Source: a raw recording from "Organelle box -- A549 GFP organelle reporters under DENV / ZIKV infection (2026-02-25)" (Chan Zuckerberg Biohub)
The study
Live A549 human lung adenocarcinoma cells, each well carrying one GFP-tagged organelle marker, were imaged in 3D on a spinning-disk confocal in two uninfected wells, one Dengue-infected well and one Zika-infected well per marker.

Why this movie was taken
It is one of 16 uninfected control fields (wells A5, B5) for the GOLGA2 marker, collected for comparison with infected fields; it comes from well A5, to which no virus was added. It was not chosen for what it shows. Left panel: GFP-tagged GOLGA2 (Golgi marker), maximum projection that may not span the whole cell depth, reduced in size, gamma 0.7, fixed contrast; the brightest parts can saturate. Right panel: label-free phase of the same field, one plane. Only a minority of cells on this plate appear to carry the tag. Scale 0.352 µm per pixel. Four frames, at 0, 6, 12 and 18 h after the first; cells can move, divide or detach unseen between them. No nuclear or membrane channel is shown. Bleaching, drift and focus are uncorrected. Fields of one well may overlap.

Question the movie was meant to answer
Without infection, what do the GOLGA2 signal and the cells' shape, number and arrangement look like over 18 h, and do they change?

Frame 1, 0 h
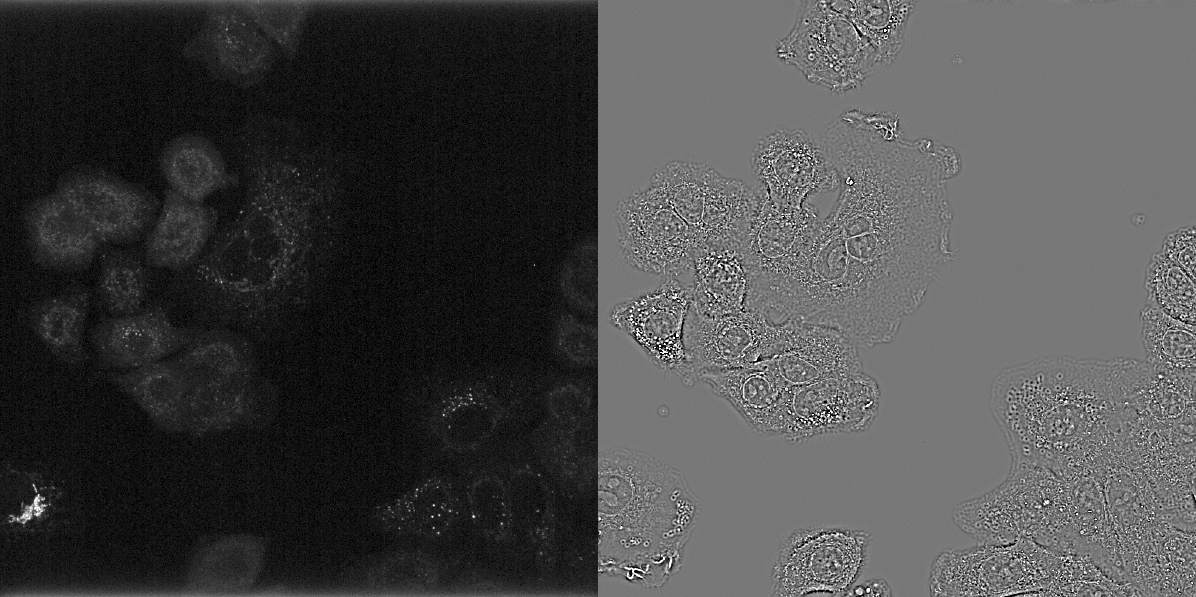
These are A549 lung adenocarcinoma cells, which grow as flat, adherent islands and crawl and divide when space is free. GOLGA2 (GM130) is a matrix protein on the cytoplasmic face of the cis-Golgi, where it helps tether vesicles arriving from the ER and link stacks into a ribbon. In interphase, microtubules and dynein normally gather that ribbon beside the nucleus; in mitosis it disperses. Dengue and Zika remodel ER membranes and send their particles out through the Golgi, so this virus-free well shows how much Golgi and cell layout vary on their own over 18 h.

At the start most cells look healthy: phase shows spread islands with distinct nuclei, granular cytoplasm and bare substrate between them. No whole cell in view is rounded for mitosis or dying; a small refractile, knobbly body at the lower field edge is cut off and cannot be judged. One very broad, thin cell with ruffled margins flanks the central island. Bright creases divide its nuclear region into at least three compartments, so it is multinucleate or has a deeply lobed nucleus.

Only one cell, at the lower left edge, clearly carries tagged GOLGA2, in a compact, branched ribbon with a short tubule-like extension, as expected for an intact interphase Golgi. Its neighbours show only dim perinuclear haze and scattered puncta, far below the tagged ribbon. That is probably mostly autofluorescence from granules and mitochondria, though weak tag expression is possible, so these puncta should not be read as fragmented Golgi.

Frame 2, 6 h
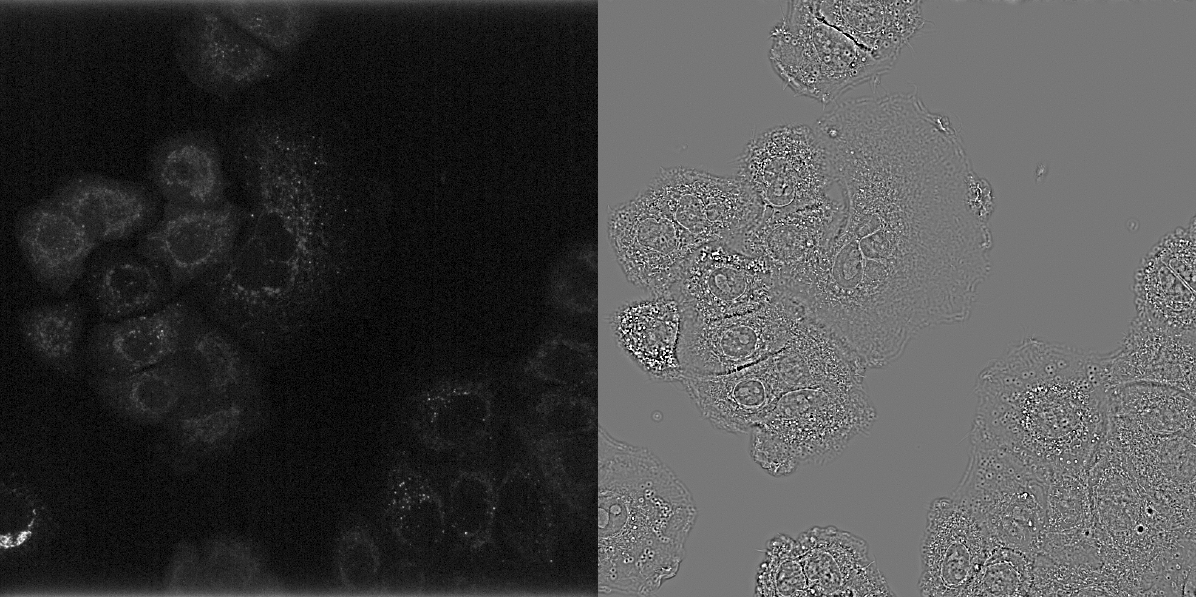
The tagged cell has reshaped its Golgi without dispersing it: the branched GOLGA2 mass is now a dense, two-lobed crescent hugging the nucleus, with a thin, beaded arm along the nuclear rim. The nucleus, still flat with clear nucleoli, has moved about 9 µm and the ribbon has gone with it, which argues against mitosis at this moment. The pair is probably held together by the microtubule-organising centre, which is not labelled here. The field edge now cuts the crescent, so any apparent loss of Golgi cannot be measured.

Around it, the islands remain attached but rearrange. The very broad cell pushes its thin lamella further over bare substrate, presumably by actin-driven protrusion, until fine strands bridge to the upper island, and a cell at the central island's lower margin sends out a blunt lobe. One compact cell has flattened, exposing a clear nuclear outline. Its left-hand neighbour, granular from the start, has withdrawn its pointed end and covers roughly 15% less area; that modest change fits altered adhesion better than mitotic rounding. At the lower field edge, where one nucleus was visible, two now lie side by side in cells with a blebbing margin, possibly recent daughters, though one may have moved in. The neighbours' dim perinuclear signal is more ring-like, which flattening or focus could explain, and none has gained a bright ribbon.

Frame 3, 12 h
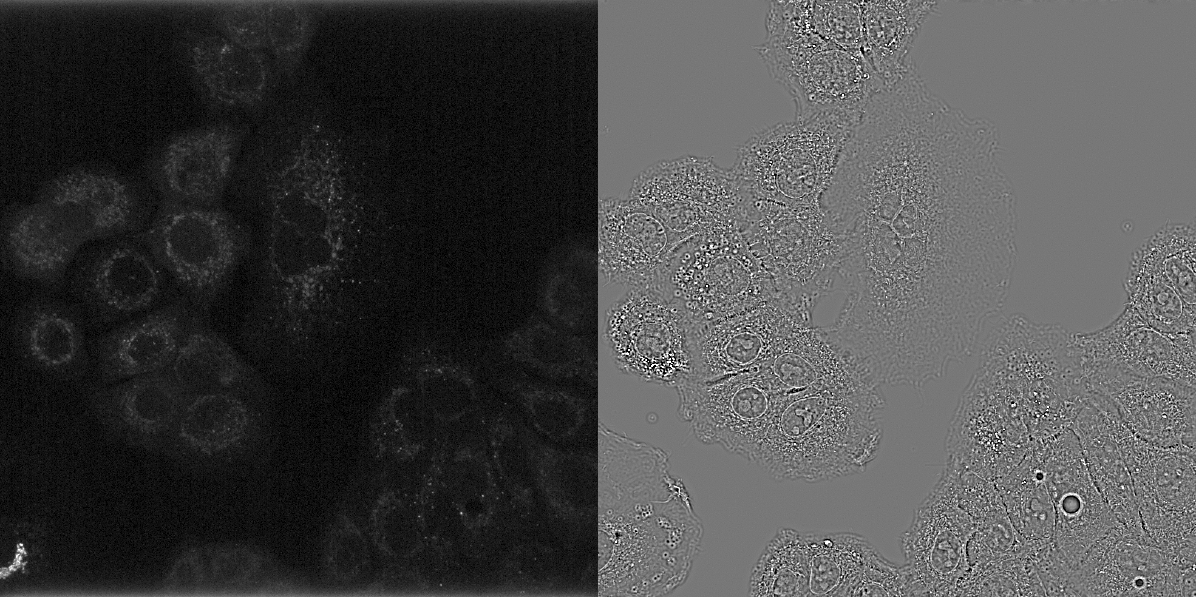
The tagged cell keeps an intact interphase Golgi while its nucleus and ribbon travel on together. GOLGA2 has gone from a two-lobed crescent with a thin beaded arm to one thick, curved ribbon along the nuclear rim. Stacks may have gathered along microtubules, but most of the nucleus has now left the field, so the ribbon may look different partly because another stretch of it is in view.

The broad cell is crawling as a whole: its nuclear region has moved roughly 20 µm from its starting place, away from the central island, leaving a cleft with strands that look like retraction fibres. Its lamella has joined the upper island and meets the right-hand island through fine strands. Dim signal still outlines abutting dark nuclear areas and phase still shows at least three compartments, so the multinucleate or lobed nucleus is stable. Threadlike texture around it fits mitochondrial autofluorescence.

The granular cell on the island's left has spread again, with one clear nucleus and no sign of a daughter, so its earlier contraction was probably a reversible adhesion change. The lower lobe has merged into a broader margin, and the central island holds the same ten or so nuclei as at the start, apart from the broad cell. In the right-hand island, a smooth sphere about 6 µm across excludes the dim cytoplasmic signal beside a nucleus, as a large fluid-filled vacuole would; two smaller ones lie nearby. In this well such vacuoles arise without virus.

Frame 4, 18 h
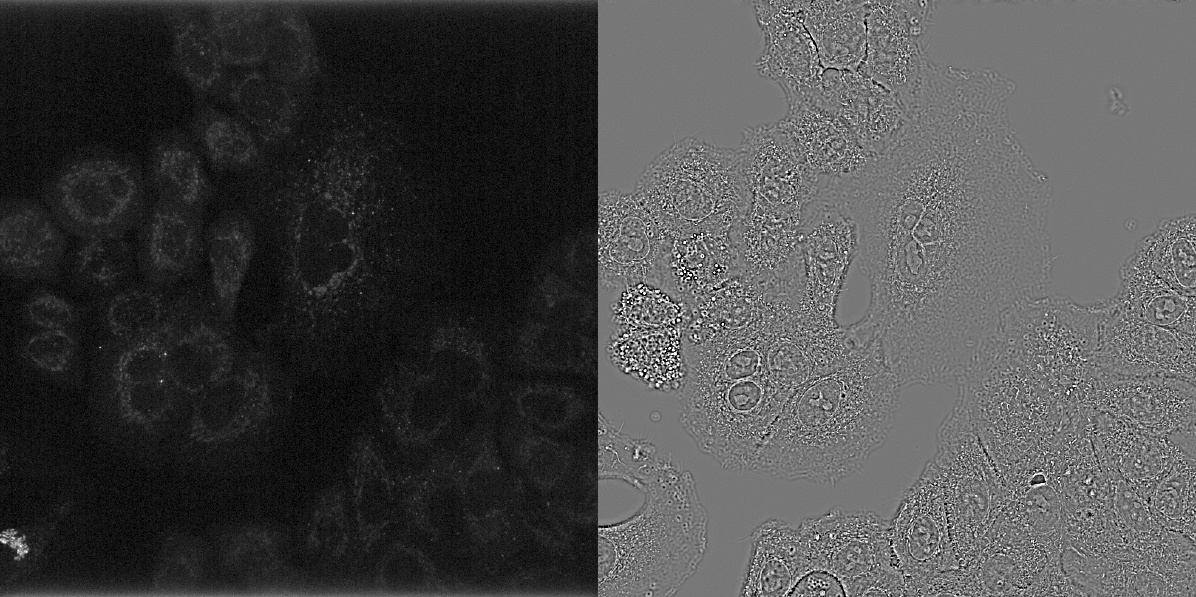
The control island is probably proliferating. At its left edge, the single granular cell has been replaced by two small, compact, equally granular cells, each with its own dim perinuclear ring, as expected of recent daughters. A second pair is likely just inside it: the other coarsely granular cell has given way to two smaller cells, one still full of the same granules and one with a cluster along its side. Above, more and smaller cells bridge to the upper island, including a spindle-shaped cell beside the cleft. Together the central and upper groups rise from about 13 to 18 visible nuclei; division is the simplest explanation, though migration could contribute. A smooth, dark-rimmed round cell, cut by the lower field edge, may be in mitosis.

The tagged cell has again repositioned its Golgi. GOLGA2 forms a compact, lobed cluster, still bright and cut by the field edge. It now caps the side of the nucleus facing a smooth oval opening, about 18 µm high, that has appeared in or beside the cell. The flat cell and gathered signal fit an interphase Golgi rather than mitotic dispersal. The opening may be a tear in the thin lamella or a gap from a neighbour.

The broad cell's lamella now broadly joins the right-hand island. Its nuclear region remains lobed or multiple, with dim patches along one side that could be autofluorescence or weakly tagged Golgi. So without virus, Golgi shape, cell number and arrangement all vary over 18 h.

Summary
Uninfected A549 cells hold their Golgi together beside the nucleus while they crawl, spread and probably divide. In other cells, dynein moves Golgi membranes toward microtubule minus ends and its loss disperses the ribbon (PMC4620150), while matrix proteins such as GOLGA2 help tether vesicles. The one brightly tagged cell fits this: its GOLGA2 is a branched ribbon at 0 h, a two-lobed crescent with a thin perinuclear arm at 6 h, a thick curved ribbon at 12 h and a lobed cluster at 18 h. Its nucleus moves with the ribbon, and by 18 h the Golgi caps the side facing a new opening in or beside the cell.

The cells around it close open substrate. The very broad cell crawls as a whole, its nuclear region moving about 27 µm in 18 h. It bridges to the upper island from 6 h, opens a cleft from the central island and touches the right-hand island by fine strands at 12 h, and joins it broadly by 18 h. Between 12 and 18 h two granular cells are each replaced by a pair of smaller cells, probably daughters. No mitosis is seen whole, but a round cell cut by the lower edge at 18 h may be one.

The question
The movie answers this partly. Phase answers the layout part well: nearly all cells stay attached and flat, while the share of the field they cover rises steadily from about 47% to 72%. The central and upper groups hold about 12 to 13 nuclei, apart from the broad cell, until 12 h and about 18 at 18 h, but migration across the field edges and unseen events between frames prevent a firm division count.

The GOLGA2 part is weak. One bright cell keeps a gathered Golgi at every time, but changes its shape. The field edge cuts it from 6 h onward, so its total signal and area cannot be compared. Other uninfected fields of this plate also show mostly compact perinuclear Golgi in tagged cells, and one rounded, probably mitotic cell with GOLGA2 scattered in a few bright dots, so dispersal would be recognisable. Those fields also contain many cells with only a dim perinuclear ring, so the dim neighbours here are most likely untagged. One cell shows possible variation, not the normal range.

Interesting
1. The broad cell keeps a nuclear region creased into at least three compartments in all four frames and does not visibly divide while the islands around it gain cells. It could be multinucleate after failed cytokinesis, polyploid or senescent. Confidence is moderate for an abnormal nucleus and low for arrest. DNA and membrane stains, EdU and p21 staining would test this.

2. Two cells of the central island are densely granular from the start, and their coarse granules reappear in the small cells that replace them at 18 h. Granules may be lipid droplets, lysosomes or lamellar-body-like organelles, which A549 cells form in long culture (PMC5085087); stress is another possibility. Confidence in inheritance is moderate. Ten-minute imaging with lipid and lysosome dyes would test it.

3. Bright puncta in the right-hand island fall by about half between 0 and 6 h and to about a quarter by 18 h, while puncta in the broad cell do not fall. Uniform bleaching or a field-wide focus change therefore explains this poorly, although local focus, or faster bleaching of a different fluorophore, could. Granules may have been cleared, moved or diluted. Confidence in a biological change is low to moderate. Untagged controls, GOLGA2 antibody staining and a once-exposed 18 h field would separate these.

4. Two lower-island cells separated by a clear border until 12 h have abutting nuclei and no visible border at 18 h, their nuclei about 12 µm apart instead of about 19. Overlap or a border lost to focus is likelier than fusion. Confidence in fusion is low. A membrane marker would decide.

